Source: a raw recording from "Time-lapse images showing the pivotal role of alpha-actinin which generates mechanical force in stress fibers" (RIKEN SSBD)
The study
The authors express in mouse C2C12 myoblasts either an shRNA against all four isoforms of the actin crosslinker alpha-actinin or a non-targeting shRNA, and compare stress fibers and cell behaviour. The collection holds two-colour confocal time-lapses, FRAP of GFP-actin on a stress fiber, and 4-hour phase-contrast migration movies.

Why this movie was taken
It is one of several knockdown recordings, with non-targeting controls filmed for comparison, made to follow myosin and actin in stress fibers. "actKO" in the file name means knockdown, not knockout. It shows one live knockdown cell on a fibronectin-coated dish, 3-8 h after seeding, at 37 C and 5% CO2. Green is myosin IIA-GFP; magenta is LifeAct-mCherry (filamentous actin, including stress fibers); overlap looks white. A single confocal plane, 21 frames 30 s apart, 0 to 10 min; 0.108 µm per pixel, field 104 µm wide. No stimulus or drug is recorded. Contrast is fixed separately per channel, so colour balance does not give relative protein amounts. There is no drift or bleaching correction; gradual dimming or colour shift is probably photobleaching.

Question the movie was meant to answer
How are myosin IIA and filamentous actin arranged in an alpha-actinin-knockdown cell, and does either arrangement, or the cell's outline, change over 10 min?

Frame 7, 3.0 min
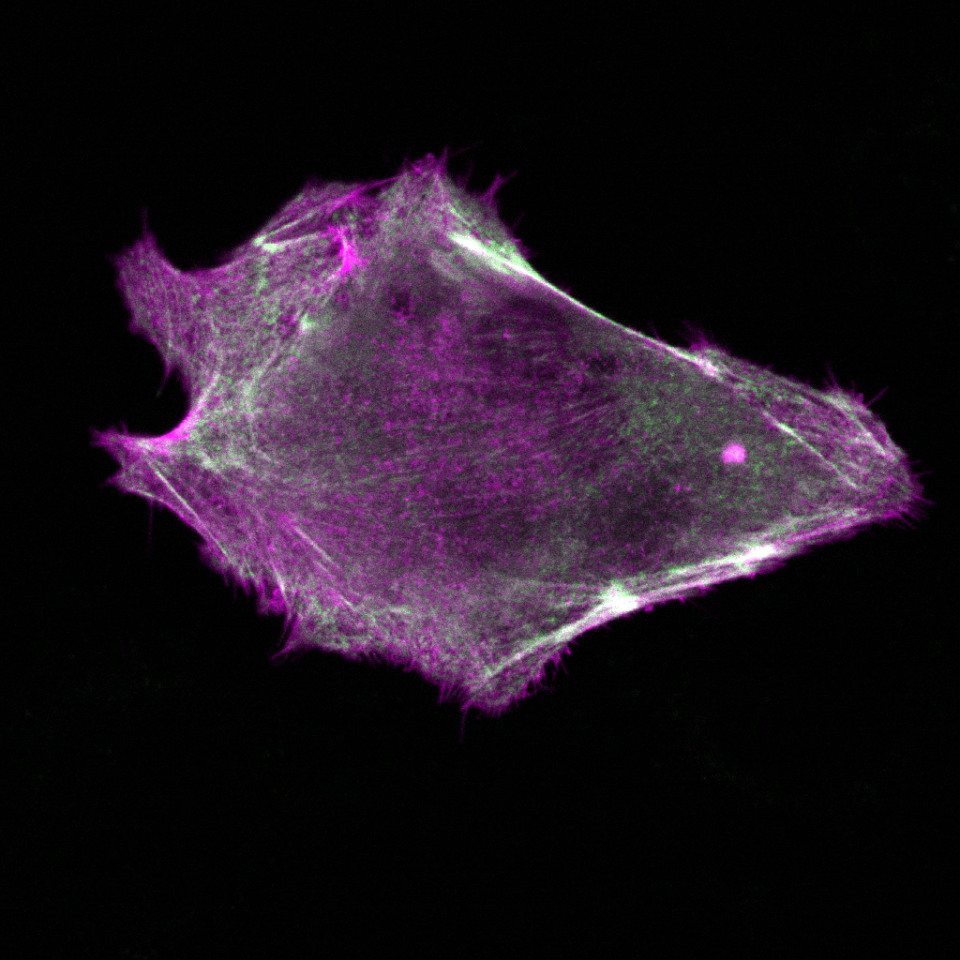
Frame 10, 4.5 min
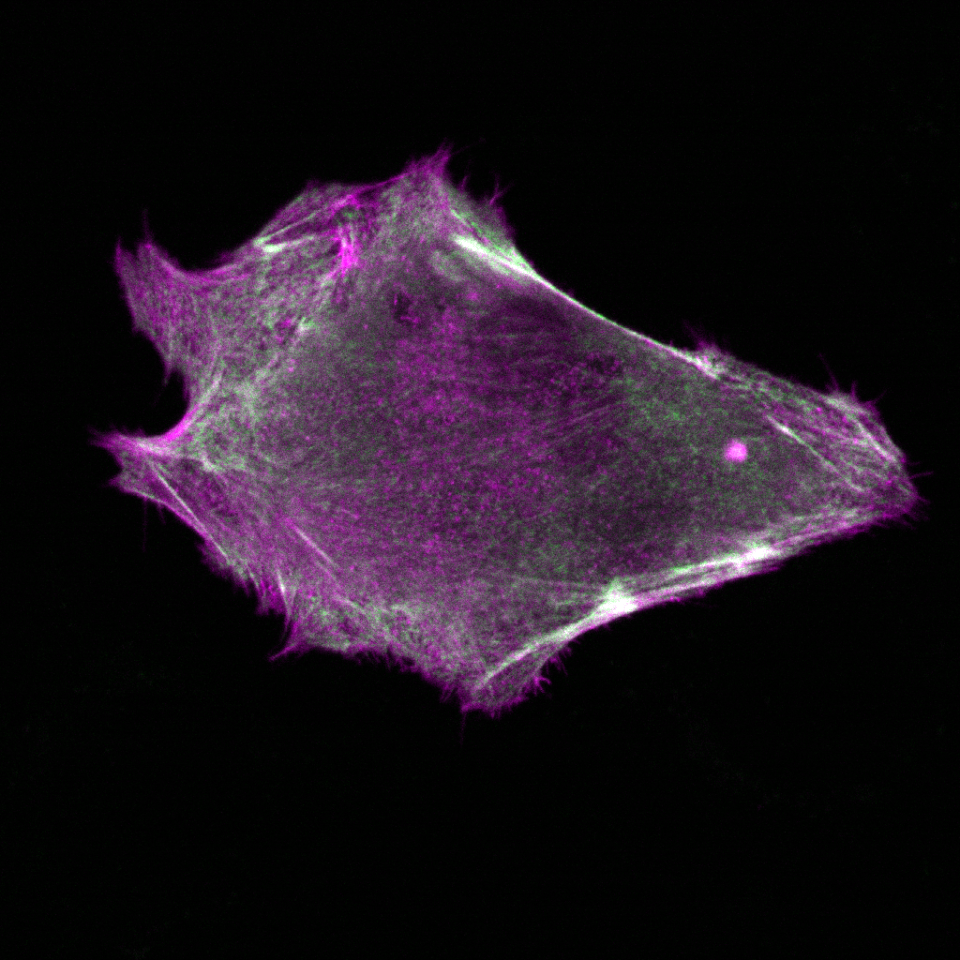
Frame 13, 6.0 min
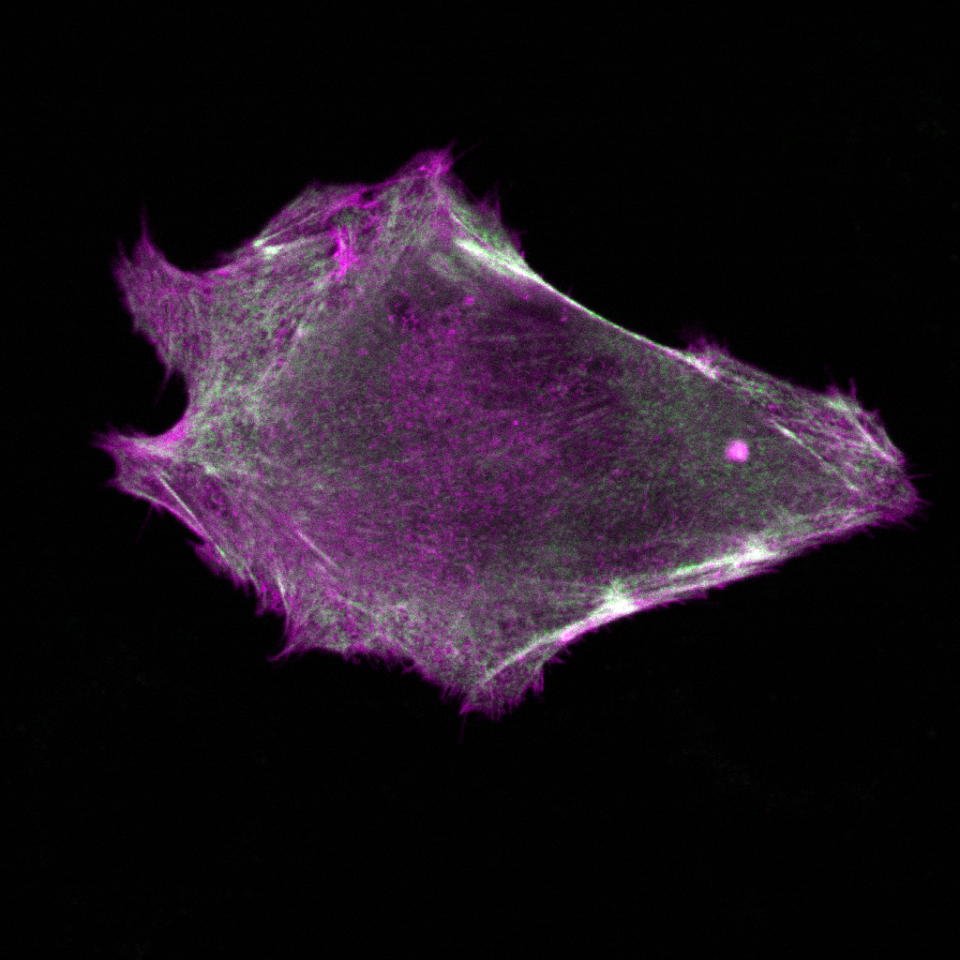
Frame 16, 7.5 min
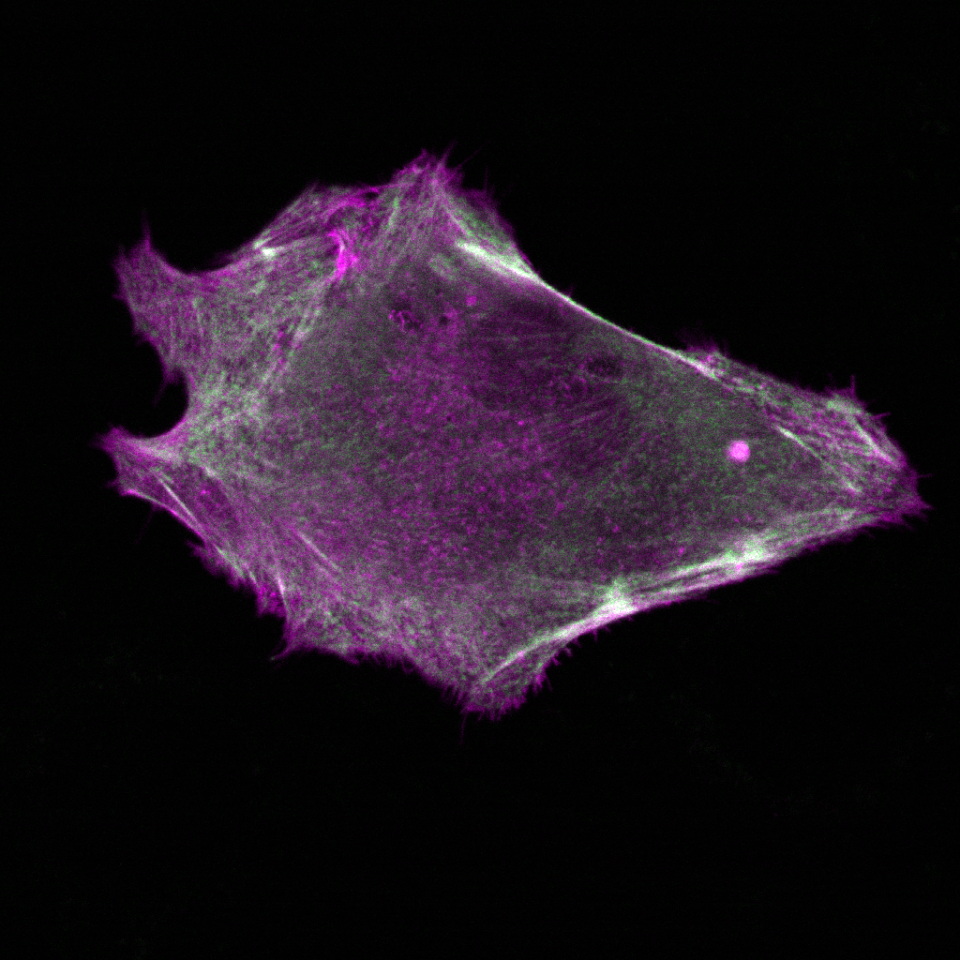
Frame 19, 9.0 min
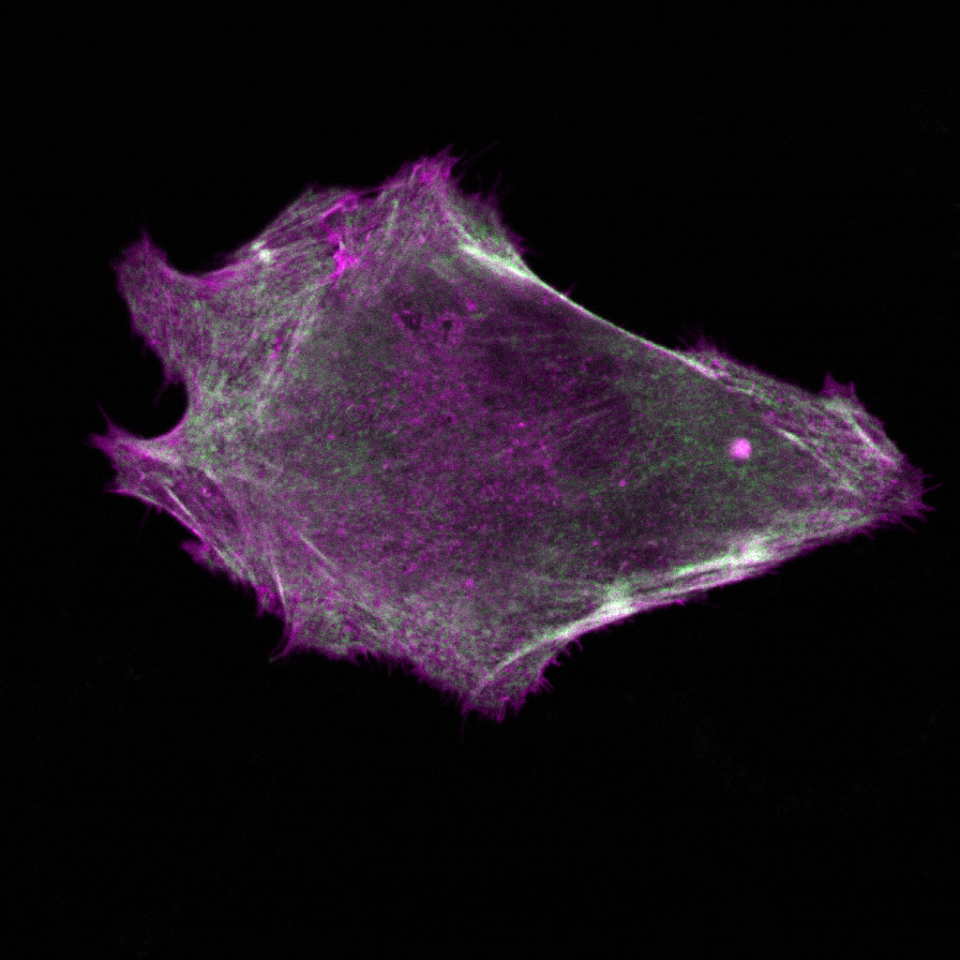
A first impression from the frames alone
Contractile lines are lost at the lobe's free edges while a track forms along its inner border. Seen: the actomyosin line along the concave margin splays by 4.5 min and no longer stands out from the mesh by 6.0 min, and both short bundles at the lobe's outer edge disperse. Over the same period the loose strands along the inner border regather, persist and run toward the actin focus, and a myosin IIA streak lengthens near the upper corner. Inference: these may be one event, with the lobe's tension-bearing line moving from its edge to a chord across its base. That could precede lobe withdrawal, or mature into a new stress fiber. The alternative is independent turnover of small bundles that happens to balance. It matters because it would show an alpha-actinin-depleted cell still choosing where to build contractile lines.

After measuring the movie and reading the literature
Edge bundles fade without a shown replacement
In one alpha-actinin-depleted muscle precursor cell, a contractile line at the edge moves inward and fades and two short bundles lose myosin at their far ends, but the inner strands said to replace them were there from the start and ended no stronger than they began.

The tests that would decide this, a loss-gain lag over many lobes, tension and z-stacks, cannot be run on one 10-min single-plane film. What follows is one lobe of one cell.

The first reader saw contractile lines vanish from a lobe's free edges while a track formed along its base, and proposed that tension had moved inward. The losses hold; a net gain along the base does not.

At the concave margin, myosin contrast on the upper arc falls from 67 to 18-29 by 4.5 min, and the peak shifts inward by about 1.5 um with actin, while the cell edge moves outward by 0.2 to 1.4 um. A free line search times the fall later, and shows a partial return to 53 at frame 18. Edge actin on the lower arc brightens before it fades. Carriage by flow is possible but weakly supported: average lobe flow is mostly downward and, by my arithmetic, accounts for less than half of the arc's speed.

In the outer pair of bundles, myosin in the far arms falls to 4-14% while their shared corner keeps its own and becomes a spot (pictures). The corner does not gain the missing myosin, so loss is as likely as contraction.

Along the inner border, strands run to the actin focus from the first frame. Myosin contrast dips from 46 to 32 and recovers to 47. That fits the reader's 'regather', and it follows the arc's loss, but there is no net strengthening and regional myosin falls about 10%. The clear gain is the upper streak, 28 to 83, mainly in myosin, since LifeAct ends where it began. It lies about 27 um from the arc with no connection shown. Its rise overlaps the arc's fall: evidence for coupling, but one overlap.

None of five other movies showed the transfer in four sampled frames each, a weak negative. A line census shows single losses and gains in knockdowns and controls, but missed the arc itself. This cell's pattern is least preserved among 30-s movies, partly through drift, and its edge speed matches the 10-min control. No knockdown effect is shown.

No projection is involved. Saturation, drift and slight or local focus change limit the numbers, but opposite changes in neighbouring features argue against a global artefact.

Inward-moving arcs and disassembly of untensed fibers are described in U2OS cells, and condensation of bundles from mesh likewise. The authors' review reports faster flow after depletion; the source paper could not be opened. I commit to separate bundle turnover, at about 0.7, as the default reading and not a demonstrated one.

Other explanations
1) One coupled event, tension moving from free edge to basal chord: about 0.1. For: arc loss overlaps the streak's gain, and border myosin recovers from 32 to 47 afterwards. Against: border strands pre-exist and end at their starting strength; the streak is remote; no tension measurement; 1 event.

2) The arc carried whole to become the border track: about 0.03. Against: it moves about 1.5 um, the border is about 6 um further in (positions), and the line fades on the way.

3) Focus, drift or bleaching artefact for the main changes: about 0.05. For: single plane, 0.5-0.8 um drift, noise could mask slight defocus. Against: neighbouring features change in opposite directions after one common correction. A local height change of the upper streak or border is not excluded.

4) Knockdown-specific fluidisation, as a non-exclusive modifier: about 0.15. For: PMC11347286 reports faster actin and myosin flow along fibers after depletion; the main pattern is least preserved among 30-s movies (10-min correlation 0.12, others 0.29-0.60). Against: the main movie also drifts most of these, which lowers that correlation; the 1-min control is lower still (-0.03 to -0.05). Drift-corrected edge speed is 0.089 (myosin) and 0.071 (LifeAct) um/min, against 0.086 and 0.084 in the 10-min control, and the other three knockdowns are slower than that control (0.028-0.055).

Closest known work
Nearest opened: PMC4714978 (passages), U2OS cells. Same: contractile arcs move inward, and fibers not under tension are disassembled. Differs: there arcs fuse into thicker bundles; here the line fades, and flow carriage is not shown. Left as new: only that an edge line moves in and fades in one alpha-actinin-depleted C2C12 cell.

PMC7877910 (opened, passages): bundles condense from cortical mesh through myosin IIA pulses, lifetimes from minutes to over 1.5 h. Possible parallel for the streak; differs in being mostly beneath the nucleus with adhesions at the ends, not visible here.

PMC11347286 (opened, passages): same knockdown in C2C12, faster flow along fibers; differs in not describing edge loss and inner gain.

PMC9958379 (source; tried, unavailable). PMC3396643 (search listing only; not opened).

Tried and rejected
Band-averaged edge/inner myosin ratio stayed 1.07-1.19 and missed the visible arc loss; replaced by profiles along the arc. Arc-region ridge score rose in LifeAct to 1.5 at about frame 5 before returning to about 1.1, and fell only to 0.84 in myosin: against a simple early loss, but too coarse for moving lines. The line search takes the maximum in a box, so it can switch strands and is biased upward. The census missed the arc and bundle losses; control other5 is excluded for bleaching. A check's cross-movie part crashed and a check returned nothing; redone in checks. Raw data: single plane, no projection, but shrunk, 8-bit, contrast-clipped and gamma-coded; clipping can blunt the bundle measurements but would not create a one-sided distal loss, because clipping understates early brightness.

